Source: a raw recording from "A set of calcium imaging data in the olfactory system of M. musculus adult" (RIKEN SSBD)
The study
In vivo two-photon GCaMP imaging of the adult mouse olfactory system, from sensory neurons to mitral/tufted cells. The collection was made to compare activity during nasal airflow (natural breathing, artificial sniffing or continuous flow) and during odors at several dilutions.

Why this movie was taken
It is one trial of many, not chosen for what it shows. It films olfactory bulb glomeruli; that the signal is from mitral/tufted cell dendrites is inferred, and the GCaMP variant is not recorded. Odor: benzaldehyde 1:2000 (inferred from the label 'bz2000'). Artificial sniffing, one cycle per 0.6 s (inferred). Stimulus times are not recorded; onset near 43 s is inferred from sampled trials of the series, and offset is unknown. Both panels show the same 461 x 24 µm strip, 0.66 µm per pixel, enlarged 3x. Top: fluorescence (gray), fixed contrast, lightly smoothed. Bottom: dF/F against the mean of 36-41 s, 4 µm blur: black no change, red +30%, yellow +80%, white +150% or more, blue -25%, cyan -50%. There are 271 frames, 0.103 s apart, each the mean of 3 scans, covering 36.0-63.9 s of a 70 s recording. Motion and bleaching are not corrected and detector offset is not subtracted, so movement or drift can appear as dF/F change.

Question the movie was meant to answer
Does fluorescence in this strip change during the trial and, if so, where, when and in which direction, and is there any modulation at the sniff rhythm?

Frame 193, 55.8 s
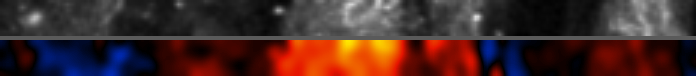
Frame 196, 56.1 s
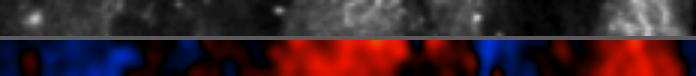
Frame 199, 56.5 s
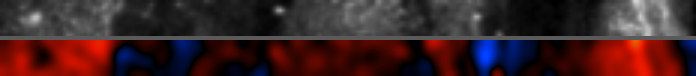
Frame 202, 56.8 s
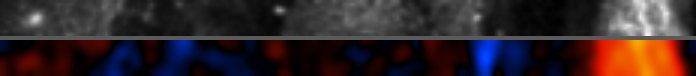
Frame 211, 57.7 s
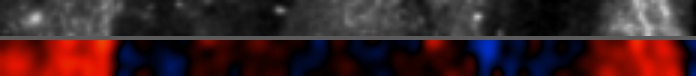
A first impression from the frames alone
Calcium falls almost to baseline and then recovers to a larger series of pulses: a possible off-response. Seen: the burst near 55.6 s reaches only about 27% and calcium falls to about 5% by 55.9 s. It then steps to about 20% at 56.1 s and peaks near 45% at 56.8 and 57.4 s, 36% at 58.0 s, 23% at 58.5 s and 11% at 59.1 s. The middle glomerulus makes no such recovery and is near baseline by 56.8 s. My notes ascribed the late pulses to residual benzaldehyde, but simple clearance should give a steady decline, not a dip followed by larger pulses. Inference: an off-response, release from odor-evoked inhibition, recovery of desensitized receptors at lower odor, or a pressure change at valve switching could all give a dip and return. Fine texture in this glomerulus changes at about the same time, so movement must be excluded.

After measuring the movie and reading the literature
After an odor, one glomerulus dips then rebounds
In one recording, when the smell apparently stopped, calcium in one mouse olfactory bulb glomerulus fell almost to baseline, then rose again for about three seconds with its sniff-locked pulses about a quarter-cycle earlier than during the odor; whether brain circuits or leftover odor caused this is untested.

What cannot be tested comes first: this is one odor trial, with no odor record, blank valve switch or repeat. The event is real; its cause is open.

The right-hand glomerulus responds early to benzaldehyde, rising near 43.4 s, and later pulses once per sniff between about 30 and 80%. Near 55.6 s its burst reaches only 37%, the middle glomerulus begins to decay, and the left one, about 30% below baseline in odor, starts to recover. Together these date the offset (inference; a check gives no times).

The right glomerulus then falls to 6% at 55.9 s, climbs to 61% at 56.8 and 57.4 s, and sinks to about -22% by 62 s. Its cycle mean rises 32 points in 0.93 s; baseline and odor plateau give at most 7.7 and 3.7. All 18 tiles of the glomerulus show it. Lateral movement is excluded, though texture changes near 55.7 s and axial movement cannot be measured. Frame averaging and smoothing are constant and could not create it. The first reader's values hold, but the rebound pulses exceed only the failed burst; the rebound is mostly a tonic hump with half the odor modulation.

Its timing is unusual. The glomerulus peaks at phase 0.99 in air, 0.75 in odor and 0.48 in the rebound. Six consecutive peaks come 0.12-0.15 s ahead of the odor-period grid, and synthetic pulses show that the estimate is unbiased. The left glomerulus has one phase before and after odor, and the middle one is constant during it, so the sniff clock is stable. The new phase is half a cycle from the airflow phase, as airflow-locked inhibition of renewed activity might give (inference).

OFF-phase circuit or receptor dynamics (about 45%) and returning odor (about 40%) remain close. For the first: the left glomerulus overshoots at offset, and the middle one does not rise again. For the second: this glomerulus responds early, its rebound drive approaches that in odor, and its phase drifts later as it fades. Airflow offset in 1 other movie gives only a fall, but is no valve blank. Dim tissue beside the glomerulus rises too, probably its halo.

The nearest opened paper, PMC13066794, reports nearly exclusive ON and OFF responses in mouse glomeruli; OFF cells around glomeruli are also known. What is left as new is a single ON glomerulus with a delayed second rise at its own sniff phase. The source paper could not be opened and may plot this trace.

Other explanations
1. Benzaldehyde returning (dead-volume slug, desorption, back-flow in the opposite half-cycle), about 40%. For: early responder, strong rebound drive, later phase while fading, antiphase timing. Against: smooth clearance gives no dip and rise; weaker odor would be expected to delay, not advance; left glomerulus was not re-suppressed. Untested: odor record.
2. Flow or pressure transient at valve closing, about 10%. For: sharp change at 55.6-56.1 s. Against: airflow offset in 1 movie gave only a fall; left rhythm keeps its phase after offset. Untested: blank odor-valve switch.
3. Receptor recovery from desensitisation or block as odor falls: counted inside the 45%. Against: dilution recovery alone would not first take the signal nearly to baseline. No receptor data.
4. Motion, focus or display, under 3%. Against: no matching displacement, 18 of 18 tiles, both panels. For: the pattern step near 55.7 s; a small axial shift cannot be measured in one plane.
5. Contamination from elsewhere, about 2%. Against: of the 30-px columns outside x 570-690, none shows this time course with phase near 0.48; the left columns rise too, but keep rising and peak at 0.04-0.07.

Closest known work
Nearest, PMC13066794 (opened): mouse mitral/tufted glomerular dendrites, GCaMP6f, awake; ON and OFF responses nearly mutually exclusive and anticorrelated. Same: OFF activity; our left glomerulus and the final suppression of the right one fit it. Left as new: one strongly ON glomerulus with a dip, a delayed second rise and a different sniff phase; not in the passages read.
PMC3578271 (opened): OFF calcium responses in juxtaglomerular neurons, latency following odor duration; different cells.
PMC8059884 (opened): glutamate input to MT dendrites, diverse time courses, some slow to return; no rebound in passages read.
PMC4672005 (opened): MT responses change with concentration and adaptation; it analyses latency across concentrations, not odor offset in passages read.
PMC6597857 (opened): inhalation-linked activity and suppression; no offset rebound in passages read.
PMC11908152 (opened): non-monotonic concentration responses; no match for offset or rebound.
PMC5719977, PMC7378796, PMC3027679 (not opened; abstracts only): background adaptation, respiration locking, airflow.

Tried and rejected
Motion: registration of three landmarks and the glomerulus; ROI width; 18 tiles. Display: gray versus colour. Saturation and repeated frames. Clock slip: left and middle phases. Estimator bias: synthetic pulses, trend orders 1-5, peak-by-peak lags; envelope plus noise alone gives amplitude 1.1 versus 12. Calcium decay: deconvolution at three time constants. Airflow switching alone: other movie. A first registration script failed. Not possible: blank valve, repeat trials, odor record, axial motion.
Could processing produce it? The 3-scan averaging (0.103 s) and smoothing are constant in time and cannot add a 3 s rebound; the 0.25-cycle shift is about 1.5 frames, seen in every cycle. Projection: none, single plane. Excerpt: 36-63.9 s of 70 s, so later recovery is unseen. Uncorrected detector offset and baseline affect percentages, not the order of events.

